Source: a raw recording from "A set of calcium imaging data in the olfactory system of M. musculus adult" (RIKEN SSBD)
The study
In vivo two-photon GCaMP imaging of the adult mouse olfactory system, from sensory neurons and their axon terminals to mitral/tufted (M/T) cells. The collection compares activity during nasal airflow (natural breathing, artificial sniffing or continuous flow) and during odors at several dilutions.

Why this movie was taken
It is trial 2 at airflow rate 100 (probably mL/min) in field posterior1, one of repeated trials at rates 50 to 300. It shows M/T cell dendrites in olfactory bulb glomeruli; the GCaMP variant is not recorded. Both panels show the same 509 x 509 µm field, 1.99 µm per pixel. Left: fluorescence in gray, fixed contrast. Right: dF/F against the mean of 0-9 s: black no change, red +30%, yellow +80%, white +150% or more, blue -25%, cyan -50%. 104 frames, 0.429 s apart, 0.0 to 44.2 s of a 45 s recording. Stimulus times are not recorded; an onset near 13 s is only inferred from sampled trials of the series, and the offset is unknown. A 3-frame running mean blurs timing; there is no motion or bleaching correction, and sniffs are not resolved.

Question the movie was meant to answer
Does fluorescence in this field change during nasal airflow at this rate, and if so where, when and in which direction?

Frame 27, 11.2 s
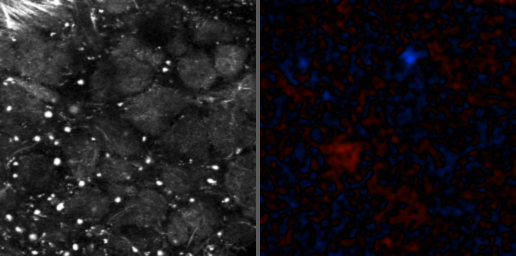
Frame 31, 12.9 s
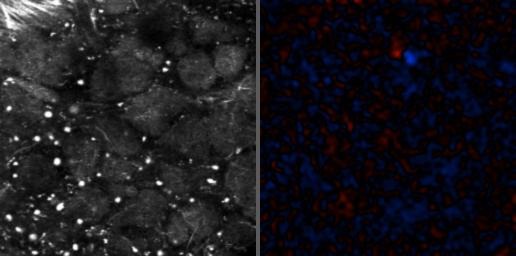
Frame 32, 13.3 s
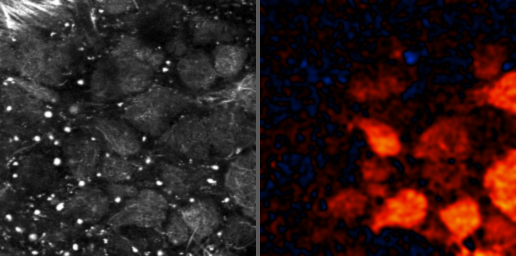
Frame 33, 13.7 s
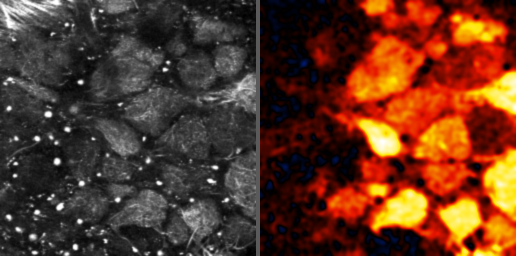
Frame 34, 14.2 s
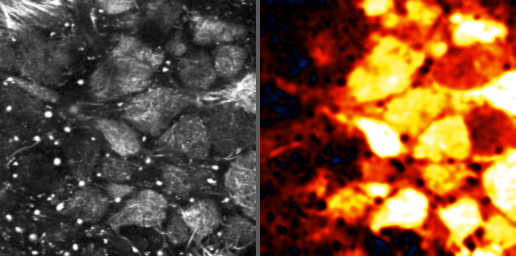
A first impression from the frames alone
Glomeruli with visible spontaneous activity are mostly those airflow drives weakly or suppresses. Seen: the faint multi-glomerular rise at 7.3 s fills the lower-left glomerulus, parts of the two touching round glomeruli and neuropil toward the fibre bundle. These units later show little lasting airflow response or fall below baseline. The weak bouts from about 27 s to the end again favour this group. The strongest airflow responders show little activity of their own before onset. One exception is the small unit below the round glomerulus, which is active at 7.3, 33.9 and 44.2 s and also responds to airflow. Known: receptor types differ in tonic activity and in sensitivity to airflow, and M/T cells can be suppressed from a tonic level. Inference: one set may carry tonic or breathing-linked input that imposed airflow removes or inhibits, while a quiet set is recruited by airflow. A dip is also easier to see in a unit that starts with tonic activity, so part of the pattern could be a floor effect.

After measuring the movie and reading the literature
Spontaneous activity does not predict glomerular airflow response
In one patch of a mouse's olfactory bulb, each of 23 outlined regions had its own repeatable level of spontaneous flicker, but over six trials that level did not detectably predict whether blowing air through the nose excites, ignores or suppresses it.

The claim is that olfactory bulb glomeruli with visible spontaneous activity are mostly those that airflow drives weakly or suppresses. I checked this in 23 hand-drawn regions of one field across six trials: four at rate 100, one at 50 and one at 200. Tonic level, breathing and sensory input cannot be measured in these files, so mechanism is untested.

The pieces are real. A faint rise near 7.3 s fills the lower-left glomerulus (+8.5%), with smaller rises in the touching round pair and upper-left neuropil. The lower-left glomerulus fluctuates and is suppressed in 6 of 6 trials. Five of 23 regions fall below baseline in all six; their activity ranks are 2, 7, 8, 12 and 15. Two strongly driven regions, upper corner and edge, are the two quietest.

The rule built from these pieces is not supported. Of the eight most active regions, three are suppressed at rate 100, against five of the other fifteen; no other cut-off shows enrichment. Activity and plateau are each repeatable, but their correlation is significant in 0 of 6 trials (rho -0.31 to 0.00), and pooled it is -0.11 to -0.16 for dF/F. In 185 tiles needing no outlines it is -0.05. The large lower glomerulus, the small lower unit and the spindle are active and driven. The 7.3 s frame includes the spindle, and its pattern does not recur.

Some results lean the reader's way. Almost all pooled estimates are slightly negative; absolute-fluorescence SD gives -0.27 to -0.29; and in 18 of 23 regions more active trials tended to have lower plateaus, though only four shared trials support this. Injected activity of 4% SD was recovered, 2% was not. A strong rule is unlikely here; a weak one is not excluded.

The late activity needs a different reading. The inner round glomerulus rises 13-20% at 27-33 s in 6 of 6 trials, after the inferred offset: an after-effect, not evidence of prior tonic input. The level at 33-44 s runs opposite to the plateau (rho -0.62), but in only one of six single trials significantly.

Three of the five suppressed regions begin with a clear excitatory transient (+44 to +80%), so they are not simply deprived of input. Excitation followed by inhibition or adaptation is inference.

Stable glomerulus-specific basal activity is already described (PMC13116878). The probable source paper could not be read. The individual observations are partly right; the proposed relation is not supported.

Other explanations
1. Airflow removes or inhibits a tonic input in active glomeruli (the reader's view). For: the lower-left unit is active, has a small transient (peak +9%) and is suppressed in 6/6. Against: no population relation; three other suppressed units first show transients of +80% (N), +56% (inner round) and +44% (U), and the dark left unit +14%. Needed test: tonic level and input imaging, not available. About 0.12 as a general rule; about 0.4 for the lower-left unit alone.

2. Floor or visibility effect. For: baseline brightness leans negative (-0.25, not significant). Against: suppression depth does not follow activity (N is deepest but rank 7), and partialling out brightness changes nothing. There is little to explain; about 0.1.

3. Post-stimulus after-effect read as spontaneous bouts. For: inner round rises in 6/6 after the inferred offset and the large lower glomerulus stays below baseline in 6/6. Against: the small lower unit shows irregular late bouts. About 0.8 for much of the 27-44 s pattern; offset time is not recorded.

4. Noise, drift or shared motion. Against: region activity exceeds the half-difference floor, cross-trial null variance is near zero, drift is about 0.5 px. Half-covariance does not remove motion or scattered light shared by both halves. About 0.05-0.1 for the main fluctuations.

5. A repeated co-active group. Against: the pairwise correlation pattern does not repeat (0.04), top pair 0.19. Breathing-linked activity is untestable at this frame rate.

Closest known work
PMC13116878 (opened) is the nearest: a stable, inhomogeneous map of basal glomerular activity in awake mice, driven partly by airflow-evoked and endogenous OSN spiking. It says receptor types differ in tonic firing and mechanosensitivity, that airflow drives OSN axons in about 50% of glomeruli with airflow-responsive mitral dendrites in about 80%, and that basal activity permits graded decreases. Same: unit-specific, stable background activity. Different: absolute ratiometric level rather than fluctuation, mixed cell labelling, and no activity-versus-airflow-sign correlation in the passages I read. What is left as new here is only a negative result in one field.

PMC12506969 (opened passages): airflow discrimination; summarises Iwata 2017 as glomerulus-specific airflow oscillations. It does not test this relation in those passages.

PMC3027679 (abstract only): nasal flow rate reshapes bulbar odor responses in rat. Different question.

PMC11908152 (abstract only): heterogeneous M/T glomerular odor responses modelled with inhibition and normalisation. Odor, not airflow.

PMC6596515 (Wu 2017, airflow patterns in the bulb): not available.

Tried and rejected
Pre-onset SD with and without dF/F normalisation and global-mode removal; 27-44 s and 30-44 s SD; skewness (0.03); absolute response (0.06); peak response (0.01); partial correlation on brightness; large regions only; group tests; cross-trial prediction (-0.24 to 0.05); cross-trial null; jackknife; synthetic injection; pairwise co-fluctuation. Added on review: enrichment counts at 12 thresholds, the reader's 14-24 s window, every third frame, offset subtraction and 185 region-free tiles. None gave a significant negative relation.

Could the display have produced the result? The 3-frame mean could hide fast activity, but thinning to every third frame (which undoes overlap, not the averaging) changes nothing; unknown offset matters little at the two values tried; 8-bit compression and hand-drawn outlines remain, the latter answered by tiles. The raw unsmoothed stack, absolute tonic level and respiration could not be tested. One field, one animal as far as known. The reader's impression itself could come from picking excerpted frames: the sign of the relation changes from frame to frame.

